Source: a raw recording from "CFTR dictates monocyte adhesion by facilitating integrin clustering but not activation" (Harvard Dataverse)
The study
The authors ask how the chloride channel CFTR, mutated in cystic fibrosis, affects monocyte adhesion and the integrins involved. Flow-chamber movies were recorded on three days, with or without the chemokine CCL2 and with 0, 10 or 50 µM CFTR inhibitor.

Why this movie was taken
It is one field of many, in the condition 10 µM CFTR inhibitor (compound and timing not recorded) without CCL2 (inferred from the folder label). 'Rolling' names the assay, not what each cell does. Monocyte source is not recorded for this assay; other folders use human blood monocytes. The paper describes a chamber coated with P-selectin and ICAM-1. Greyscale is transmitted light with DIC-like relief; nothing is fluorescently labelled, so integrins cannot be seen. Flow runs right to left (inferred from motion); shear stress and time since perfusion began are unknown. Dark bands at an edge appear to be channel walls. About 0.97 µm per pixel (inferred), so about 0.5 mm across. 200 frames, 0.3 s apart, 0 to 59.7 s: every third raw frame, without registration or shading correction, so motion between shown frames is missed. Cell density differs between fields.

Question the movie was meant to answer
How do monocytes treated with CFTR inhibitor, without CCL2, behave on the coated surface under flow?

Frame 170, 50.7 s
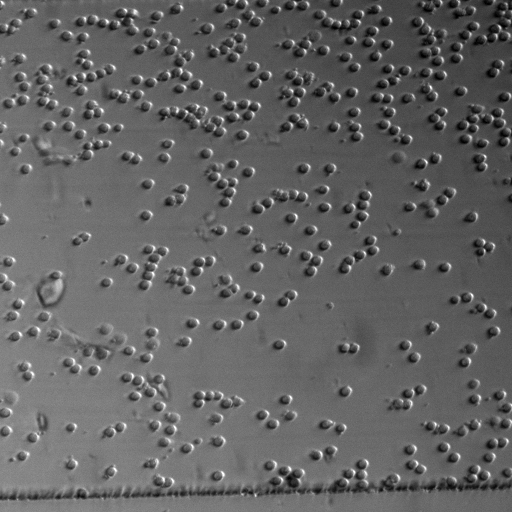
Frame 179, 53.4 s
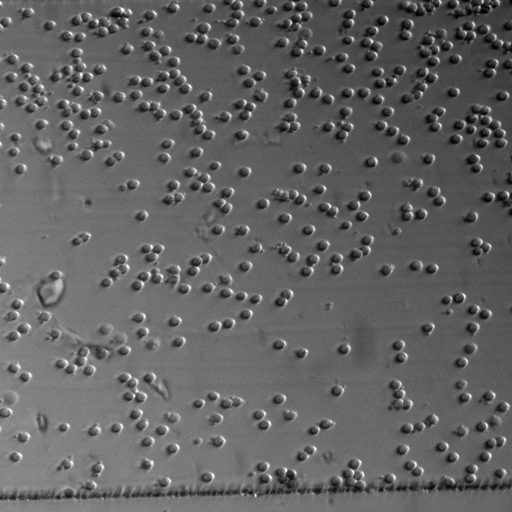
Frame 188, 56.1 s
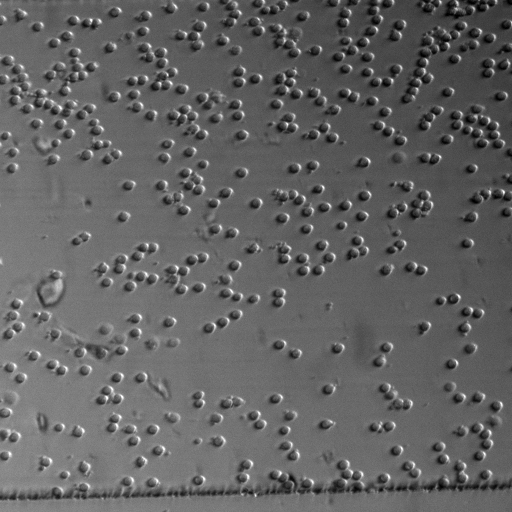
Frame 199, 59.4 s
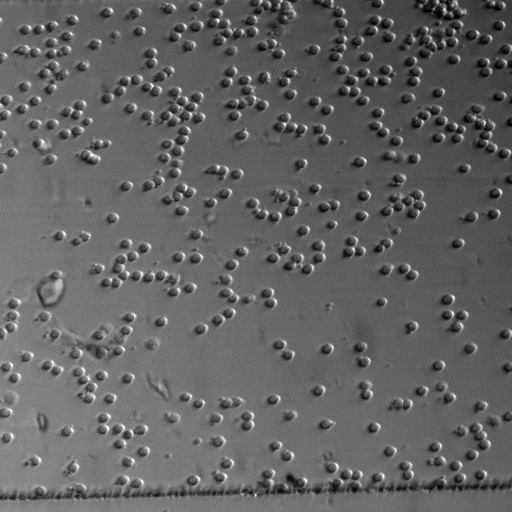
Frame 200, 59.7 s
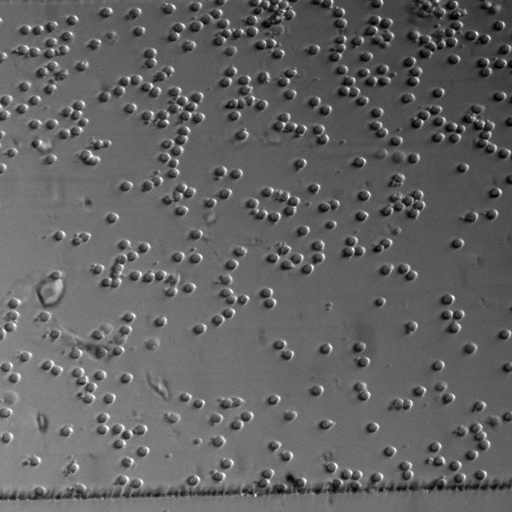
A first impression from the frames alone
One monocyte slows progressively from a fast run to near standstill, without CCL2. In the close-ups this cell advances tens of µm/s between 52.8 and 53.4 s, then roughly 5 µm/s to 54.3 s, 1–2 µm/s to 57.9 s and below about 1 µm/s by 59.7 s (my estimates from panel positions). Most cells seen here skip and re-catch abruptly or pause and resume; a one-way slowdown over about 6 s, away from any held cell, looks more like a rolling-to-arrest transition. It also shows a sharper bright centre than its neighbours. Inference: progressive integrin engagement, triggered by P-selectin binding, could do this, but a local patch of dense P-selectin, or simply accumulating selectin bonds after a re-catch, would look similar. The notes recorded only its first slowing to about 5 µm/s.

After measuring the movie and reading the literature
A rolling monocyte jumps, re-catches, then creeps
One monocyte rolling on an adhesive surface jumped twice, slowed over about two seconds and then crept steadily at just over 1 µm/s to the end of the film, having made a similar slowdown and moved off again a few seconds earlier, which looks like ordinary stop-and-go rolling.

Whether integrins slowed this cell cannot be tested here: nothing is labelled, no blockade was done, and the recording ends before the cell's fate is known. What follows concerns its motion.

The cell is real and easy to follow, but it did not brake progressively for six seconds. It skipped about 16 pixels in one 0.3 s step, was caught for two or three frames, skipped another 15 pixels, and slowed from about 6 to 1 µm/s in 1.8 s. It then moved steadily at about 1.2 µm/s for the last 4.8 s, with no further slowing. This is creep and not arrest.

It had done something similar just before. After an earlier skip it slowed to 0.5 µm/s, then picked up and broke away at up to 53 µm/s. That slow phase was shorter, and a neighbour was close when it sped up, so it shows that slowing in this cell need not be one-way, without proving what will follow the second time.

The end state usually does not last. Of 20 isolated creep spells in this movie, 15 sped up again within ten seconds and one arrested; in six movies 79 of 112 sped up and two arrested. The particular skip-then-slow pattern is uncommon, 4 of 43 isolated skips here and 14 of 181 over six movies, but read backwards in time it precedes 10 of 197 skips. A process that switches a cell towards arrest should be one-directional; the overall counts show little of that. Two fields lean towards forward slowing, so a modest directed component remains possible.

The pattern appears in untreated, inhibitor-treated and CCL2-treated fields, with too few fields for comparison. A special surface patch is not favoured but is not excluded: three of four other tracks also crept at that spot, yet cells creep as slowly around it and one passed fast. The bright rim persists but the bright centre does not stand out later.

Stop-and-go rolling is the best explanation. Jumps on tether failure and slower rolling with several tethers are published for neutrophils on P-selectin, and P-selectin activation of integrins without chemokine is published too. Bonds, tethers and integrins are all inference here. The 0.3 s sampling hides shorter pauses, and the end of the recording makes the slowdown look final. The source paper could not be read. I would not pursue this observation.

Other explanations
1) Integrin-supported slow rolling primed by P-selectin (about 6%). FOR: ICAM-1 is in the described coating; published mechanism in neutrophils; slight forward lean in other2 and other8. AGAINST: plateau, not arrest; earlier reversal in the same cell; near-equal time-reversed counts. Blockade is the needed test and was not possible.
2) Local dense ligand patch (about 5%). FOR: 3 of 4 other tracks crossing within 12 px in x and 10 px in y also creep there (medians 1.8, 1.1, 1.7 µm/s), which formally meets part of the first reader's refutation. AGAINST: cells creep as slowly around it (median 1.4 µm/s in the wider region against 1.6 at the spot), and the fourth passes at median 8.7 µm/s (kymograph).
3) Identity or tracking error (about 1%). AGAINST: a single candidate cell by eye in frames 160-200; local template tracking and whole-field linking agree, though both use template matching.
4) Flow shadow or neighbour contact: the out-of-focus body stays fixed as cells pass. Not tested separately; contact is possible for the earlier re-acceleration, not for the final slowdown.

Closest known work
Nearest opened: PMC4928115 (passages): mouse neutrophils rolling on P-selectin; each tether break gives a forward microjump. Same: jumps interrupting rolling on P-selectin. Differs: neutrophils, labelled membrane, 10 dyn/cm2, tethers seen. What is left as new: only that the jump-and-settle pattern is seen in monocytes here, including one under 10 µM CFTR inhibitor, which is not a new phenomenon.
PMC8230032 (passages): review; jerky rolling, and multiple tethers reduce rolling velocity. Differs: neutrophils.
PMC9692129 (passages): P-selectin activates neutrophil beta2 integrins without chemokine, within under a second locally and minutes globally. Same: the proposed mechanism. Differs: labelled integrin, neutrophils.
PMC3656870 (passages): monocytic-cell tethers in arrest on VCAM-1 with MCP-1, by AFM. Differs: alpha4beta1, no rolling movie.
PMC13685610 (passages): later related paper citing the source; leukocytes including monocytes roll through PSGL-1 and adhere firmly after chemokine.
Not opened, search results only: PMC3849276, PMC5291781, PMC10164934.

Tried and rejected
Claimed first, then withdrawn: (1) that post-skip slowing is a directed population process; the isolated, time-reversed comparison removed most of it. (2) That the earlier slowdown was near-identical; it was shorter and had a close neighbour. (3) The first fate count, 12 of 12 resumed, favoured cells that resumed before the end; replaced by a fixed 10 s window. (4) 248 of 395 creep spells resumed includes crowded cells whose identity can swap; a montage showed doubtful links in clusters. The isolated count, 15 of 20, replaces it.
Arrest looked commoner in CCL2 fields (15/72 and 12/123 creep spells, against 13/395 in main) but also in inhibitor-only other2 (23/237), and isolated cells show 2 of 112; no treatment claim is made.
Excerpting: keeping every third raw frame hides pauses and skips under 0.3 s, so the 'fast run' speeds are step averages, and the recording's end cuts off the cell's fate, which makes the slowdown look one-way. There is no projection or averaging, and no registration; stage drift is excluded by the fixed debris.

